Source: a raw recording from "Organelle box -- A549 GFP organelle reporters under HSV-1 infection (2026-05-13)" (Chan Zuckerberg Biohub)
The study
Live A549 human lung adenocarcinoma cells, each well carrying one GFP-tagged organelle marker, were left uninfected or given mCherry-tagged herpes simplex virus 1 (HSV-1) at MOI 3. For this marker the archive has 16 fields of one infected well and 9 of one uninfected well.

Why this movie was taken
It is one infected field (well C5) of a systematic collection recording organelle markers with and without virus; it was not chosen for what it shows. Top left: GFP-RAB11A, a marker for recycling endosomes. Top right: label-free phase reconstructed from brightfield. Bottom left: the virus's mCherry, which fills infected cells. Bottom right: Hoechst (DNA). Spinning-disk confocal; GFP is a maximum projection that may not span the whole cell depth, the others single planes. Eight frames, at 0, 3, 6, 9, 12, 15, 18 and 21 h after virus was added; cells can move, divide or detach unseen between frames. 0.352 µm per pixel. Fluorescence has fixed contrast and gamma 0.7; the brightest parts can saturate. Bleaching, drift and focus are uncorrected. Fields of one well may overlap and are not independent replicates.

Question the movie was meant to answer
Do the RAB11A signal, cell shape, nuclei and viral mCherry change over 21 h after virus is added, and if so when and in which cells?

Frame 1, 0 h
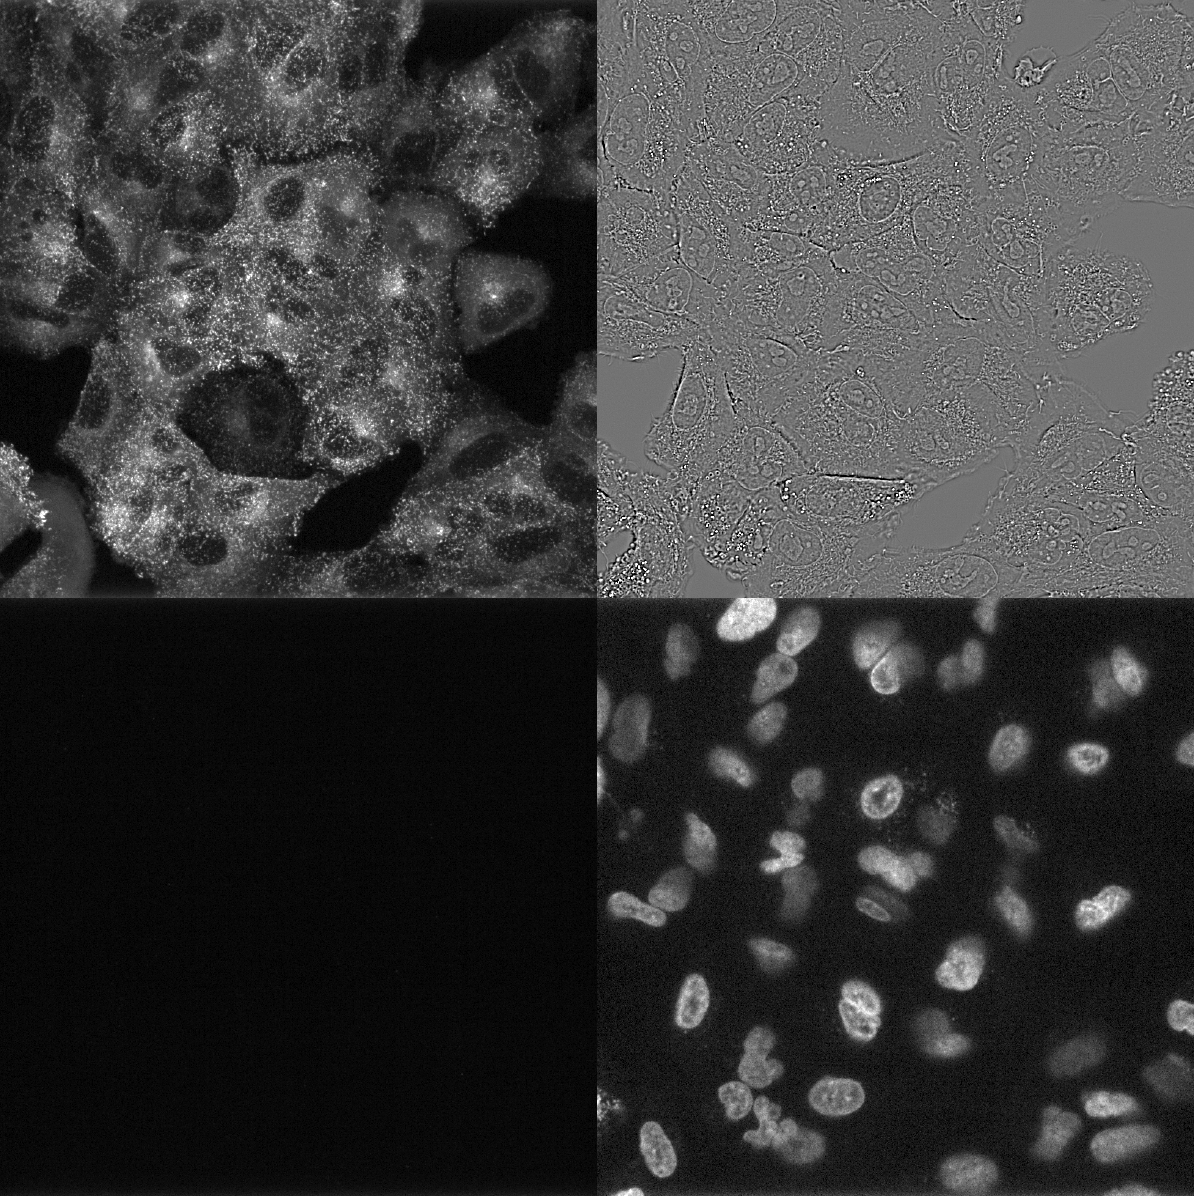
These A549 lung epithelial cells are still in their baseline state, spread in flat, touching islands with bare gaps between them. RAB11A is a small GTPase that, when loaded with GTP, recruits motors and tethers to recycling endosomes, so that internalised receptors and membrane return to the surface. In many cells GFP-RAB11A gathers into a bright cluster beside the nucleus, probably the pericentrosomal recycling compartment where microtubules converge, and many small puncta, likely carriers and peripheral endosomes, spread through the cytoplasm. The nuclei exclude it. One large cell within the main island carries little GFP, which more likely reflects low expression than a virus effect this early.

HSV-1 delivers its genome to the nucleus, expresses genes there in a cascade, replicates its DNA and assembles capsids, which acquire their final envelope on cytoplasmic membranes. Other work implicates RAB11 and endocytic membranes in that last step, so the infection may reorganise this compartment.

No cell shows mCherry above background, as expected before viral genes are expressed; incoming particles would probably be too faint to see, so this does not tell us which cells have taken up virus. The nuclei are mostly smooth ovals with textured chromatin, some lobed or overlapping, and phase shows distinct nucleoli, with no widespread rounding.

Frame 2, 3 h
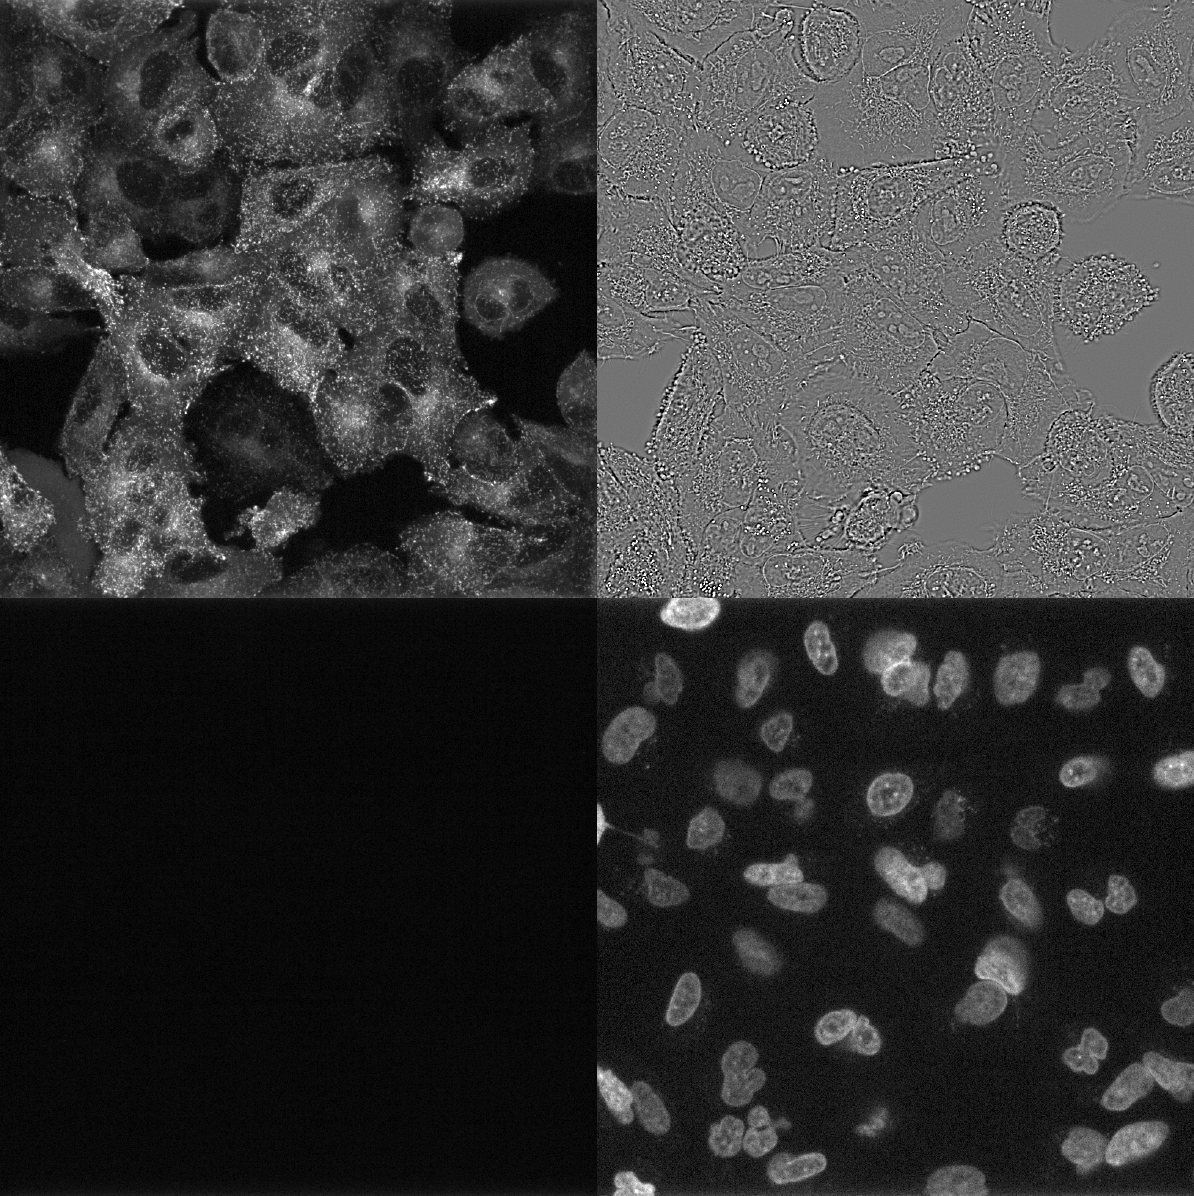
Several cells are pulling in their edges and rounding up, opening gaps in the island, while most stay spread. The compact cells mostly keep intact, non-condensed interphase nuclei, which argues against mitosis and suggests weakened adhesion or stronger actomyosin contraction. Beside the low-GFP cell, another cell has contracted and blebbed around small, irregular DNA. It sits where a stretched cell with a smooth oval nucleus lay at 0 h. It may be dying, but division or a reversible contraction could also produce blebs and compact DNA.

Rounding could be an early effect of HSV-1, but stress from inoculation or ordinary movement and turnover would look similar. One of the compact cells, near the top, carries mCherry barely above background, perhaps the first viral protein detectable here. No other cell does, which does not rule out entry or early gene expression elsewhere.

GFP-RAB11A still marks juxtanuclear clusters and peripheral puncta in many cells, so the recycling compartment remains largely organised. Its puncta look sparser in places, but thinning cells, bleaching or focus could account for that. The sharper chromatin foci may also be a focus effect.

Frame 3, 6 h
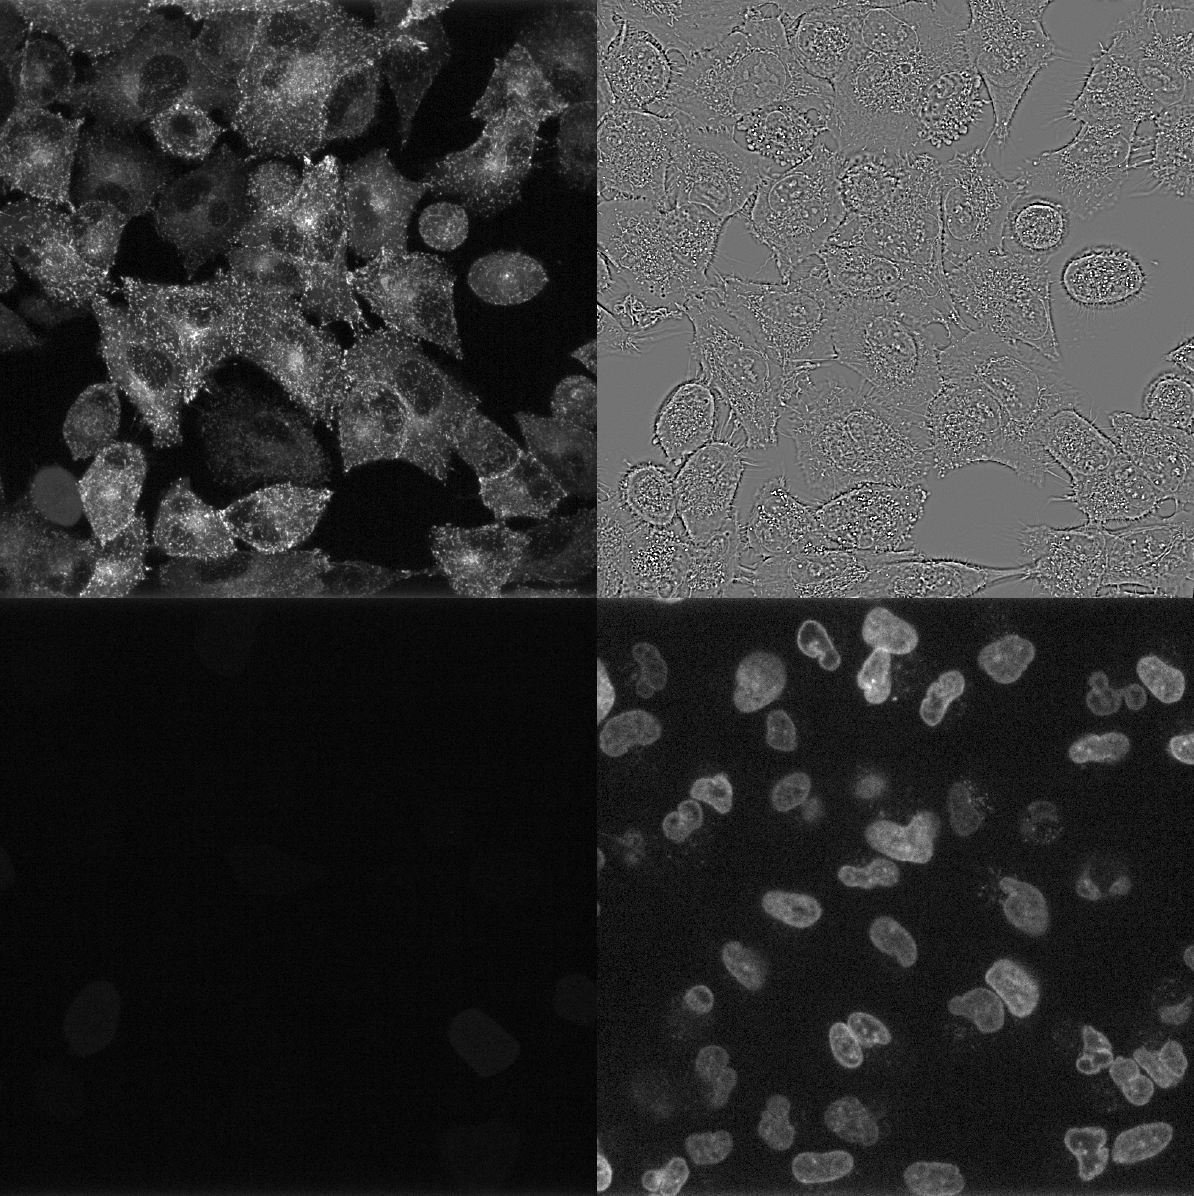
Viral gene expression has now reached a detectable level in about eleven cells: mCherry is clearest in one compact cell at the left edge of the island, one at its lower right and one at the right edge, and barely above background in several others. This uneven start probably reflects differences in genome dose, entry time or cell state; in other HSV-1 cultures onset varies by more than 3 h between cells (PMC5671993).

The left cell was long and spread at 3 h; it has since rounded, and its nucleus has gone from an elongated oval to a small, dim-centred circle. Near the top, the compact cell that was barely positive at 3 h now has Hoechst concentrated at the nuclear rim, consistent with viral replication compartments displacing chromatin, though focus could contribute. The two rounded cells at the right also carry very faint mCherry, so their rounding accompanies the start of viral expression.

More cells retract and the cell-covered area falls from about 90% to 81%, whereas uninfected fields go on filling their gaps over the same hours. RAB11A clusters and puncta persist in many cells.

Two spread cells with intact nuclei now occupy the site of the blebbed cell, so division, recovery or replacement are all more likely than simple death.

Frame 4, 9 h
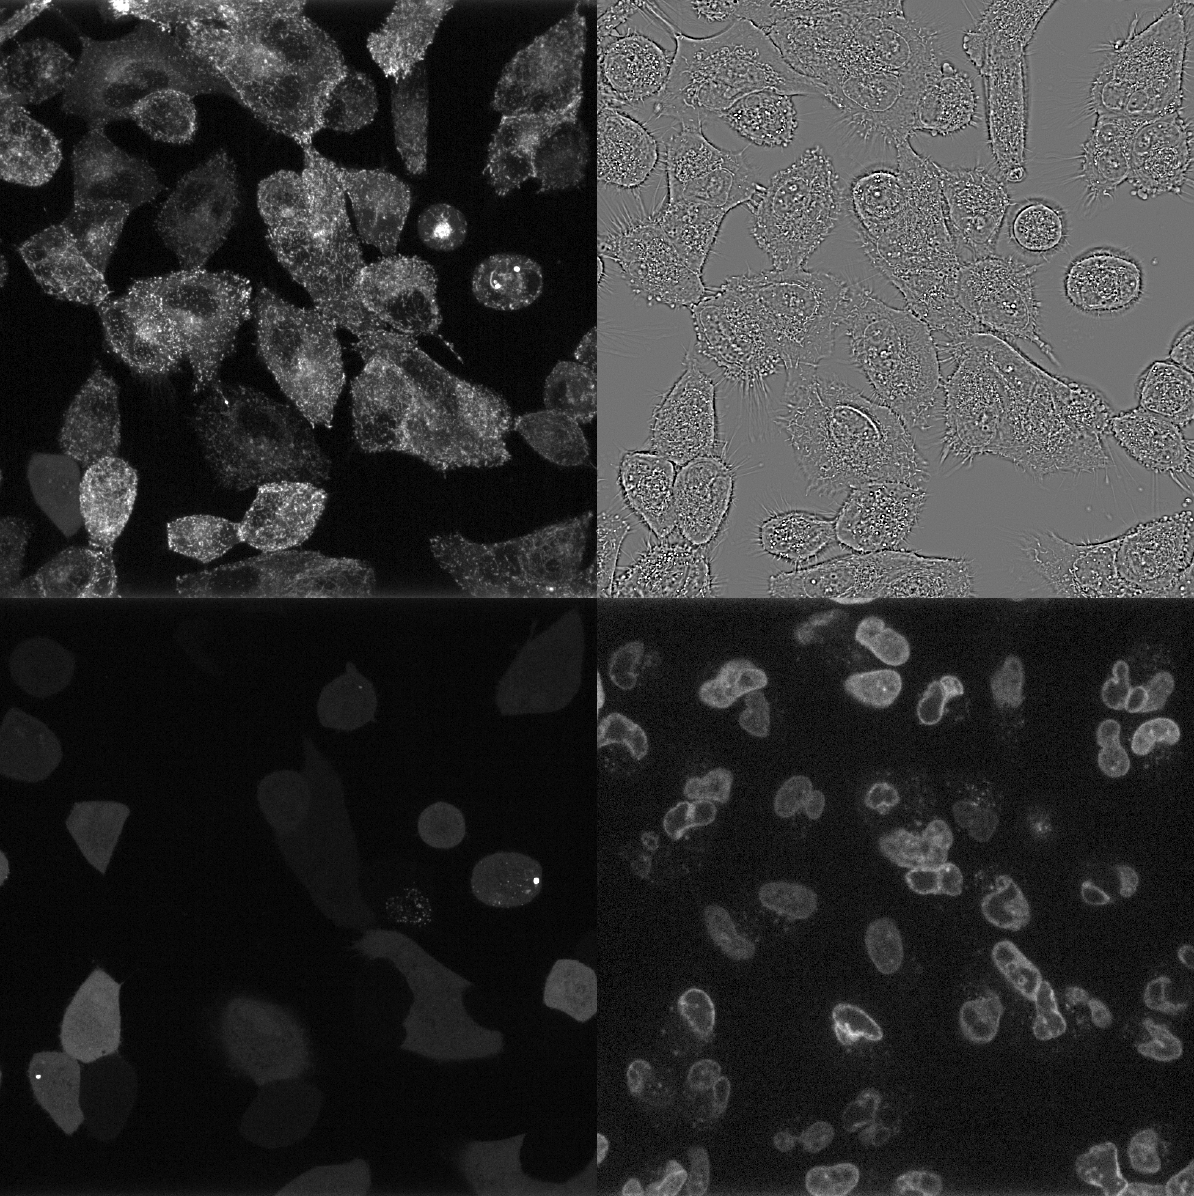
Viral gene expression has spread to about two dozen cells, and mCherry has climbed strongly in the early left-hand cell. Brightness still varies widely, so the cells are probably at different stages. One central cell instead carries mCherry grains over its nucleus with little diffuse signal. Its Hoechst has drawn to the nuclear rim around a dim centre, so the grains are probably viral protein in an infected nucleus, although their nature is unclear.

The two rounded cells at the right now express mCherry clearly. In both, GFP-RAB11A has condensed into large bright clumps, suggesting clustered or aggregated recycling membranes. In many spread or contracting cells the opposite appears: juxtanuclear clusters are less distinct and fine puncta lie more evenly, perhaps through altered microtubule transport, though cell thickness and focus contribute.

Hoechst now outlines more nuclei, including those of the left-hand and low-GFP cells, both mCherry-positive. This supports expanding replication compartments pushing chromatin outward. In the low-GFP cell mCherry is already somewhat brighter over the nucleus than around it. Further retraction has separated cells, and they now cover about two thirds of the field, probably through weakened adhesion.

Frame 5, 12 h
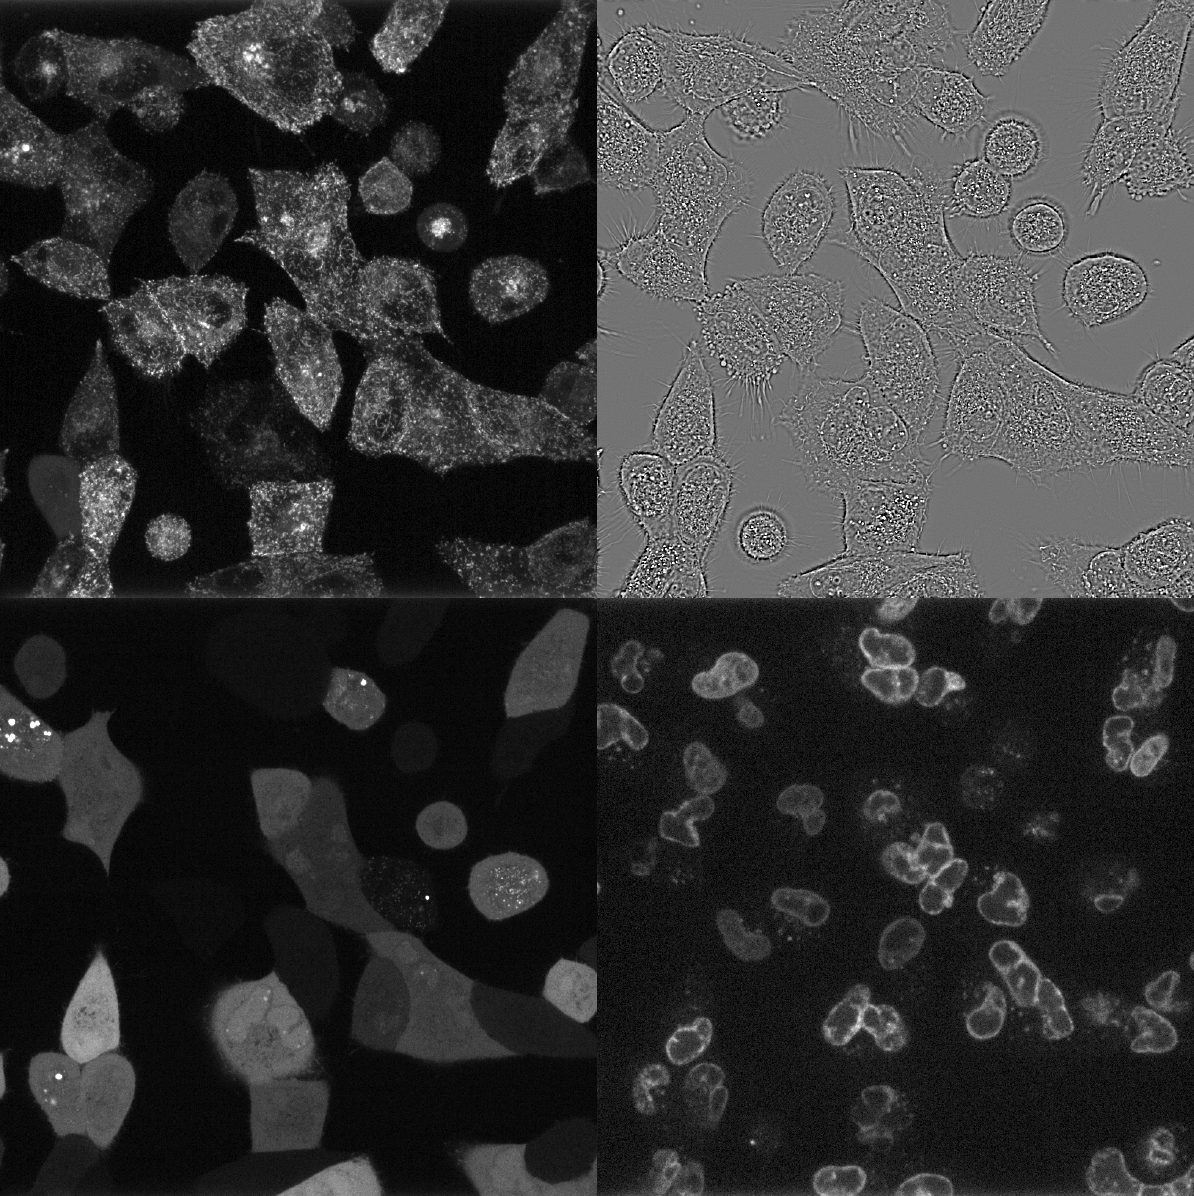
Viral protein accumulation is now in its steep phase: cells already positive at 9 h are much brighter, and faint mCherry appears in new ones. Sharp steps in mCherry between touching cells suggest they remain separate and at different stages.

In the low-GFP cell, Hoechst retreats to the rims of enlarged, dim-centred lobes, and mCherry fills areas there that look nuclear, split by darker lines. This fits replication compartments excluding chromatin, with mCherry entering or being retained.

Saturating mCherry spots have multiplied in a left-edge cell, and puncta gather centrally in the oval right-hand cell, whose RAB11A clumps have broken into a central cluster. They may be assembly sites, aggregates or lysosomal material; overlap alone does not show envelopment.

RAB11A has regathered beside the nucleus in the large, faintly positive upper cell, so the dispersal I noted at 9 h is not a uniform, one-way change.

Three more cells have rounded with little or no mCherry, while several bright cells stay spread, so rounding and mCherry level remain poorly coupled.

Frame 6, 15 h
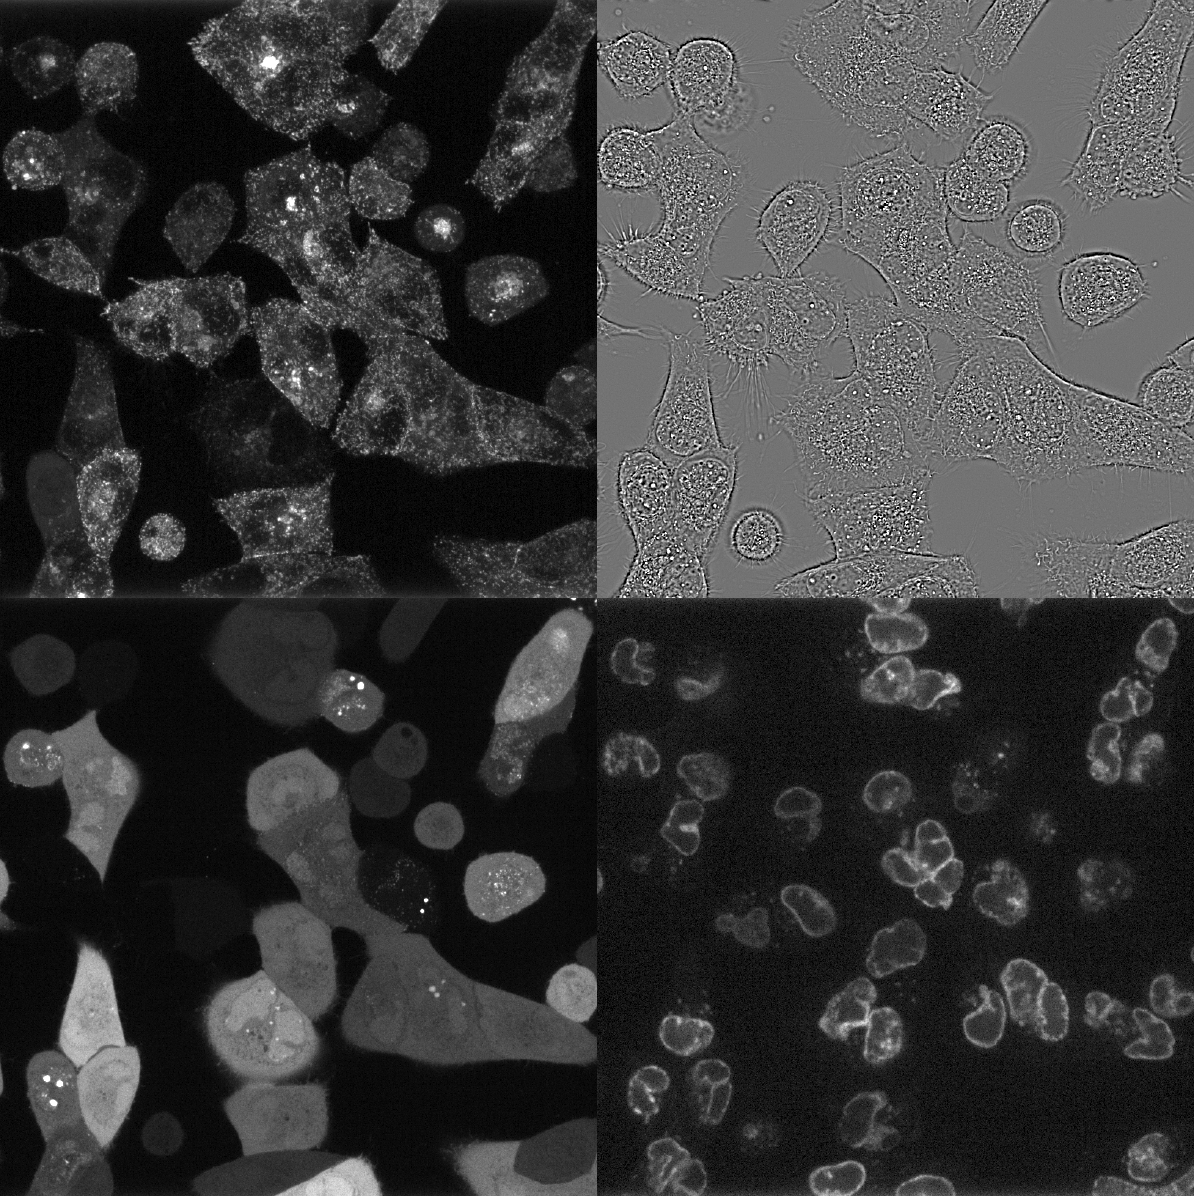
Infection has moved deeper into its late phase: the spindle-shaped cell above the low-GFP cell goes from barely positive to bright mCherry, more than a tenfold rise in three hours, and more nuclei become swollen outlines with dim centres. A spread cell near the left edge now joins the low-GFP cell in having mCherry brighter over the nuclei than in the cytoplasm, suggesting nuclear import or retention, probably around replication compartments.

The three touching cells at the lower right have lost the sharp mCherry steps I used at 12 h as evidence of separateness. The dimmer two rose while the middle one hardly did, and the elongated cell above, joined to the middle one by a neck, has also come up to match it. This fits cytoplasmic mixing through cell fusion, but RAB11A puncta still line the borders between the three cells and independent catch-up is possible, especially for the outer cell.

RAB11A is regathering into bright juxtanuclear clusters in the upper cell and several central cells, further weakening lasting dispersal. In the oval right-hand cell, its cluster and the mCherry grains both occupy the centre, without showing envelopment.

The spotted left-edge cell has rounded, as has an almost mCherry-negative neighbour. The grainy central cell keeps a marginated nucleus and a low, slowly rising diffuse mCherry.

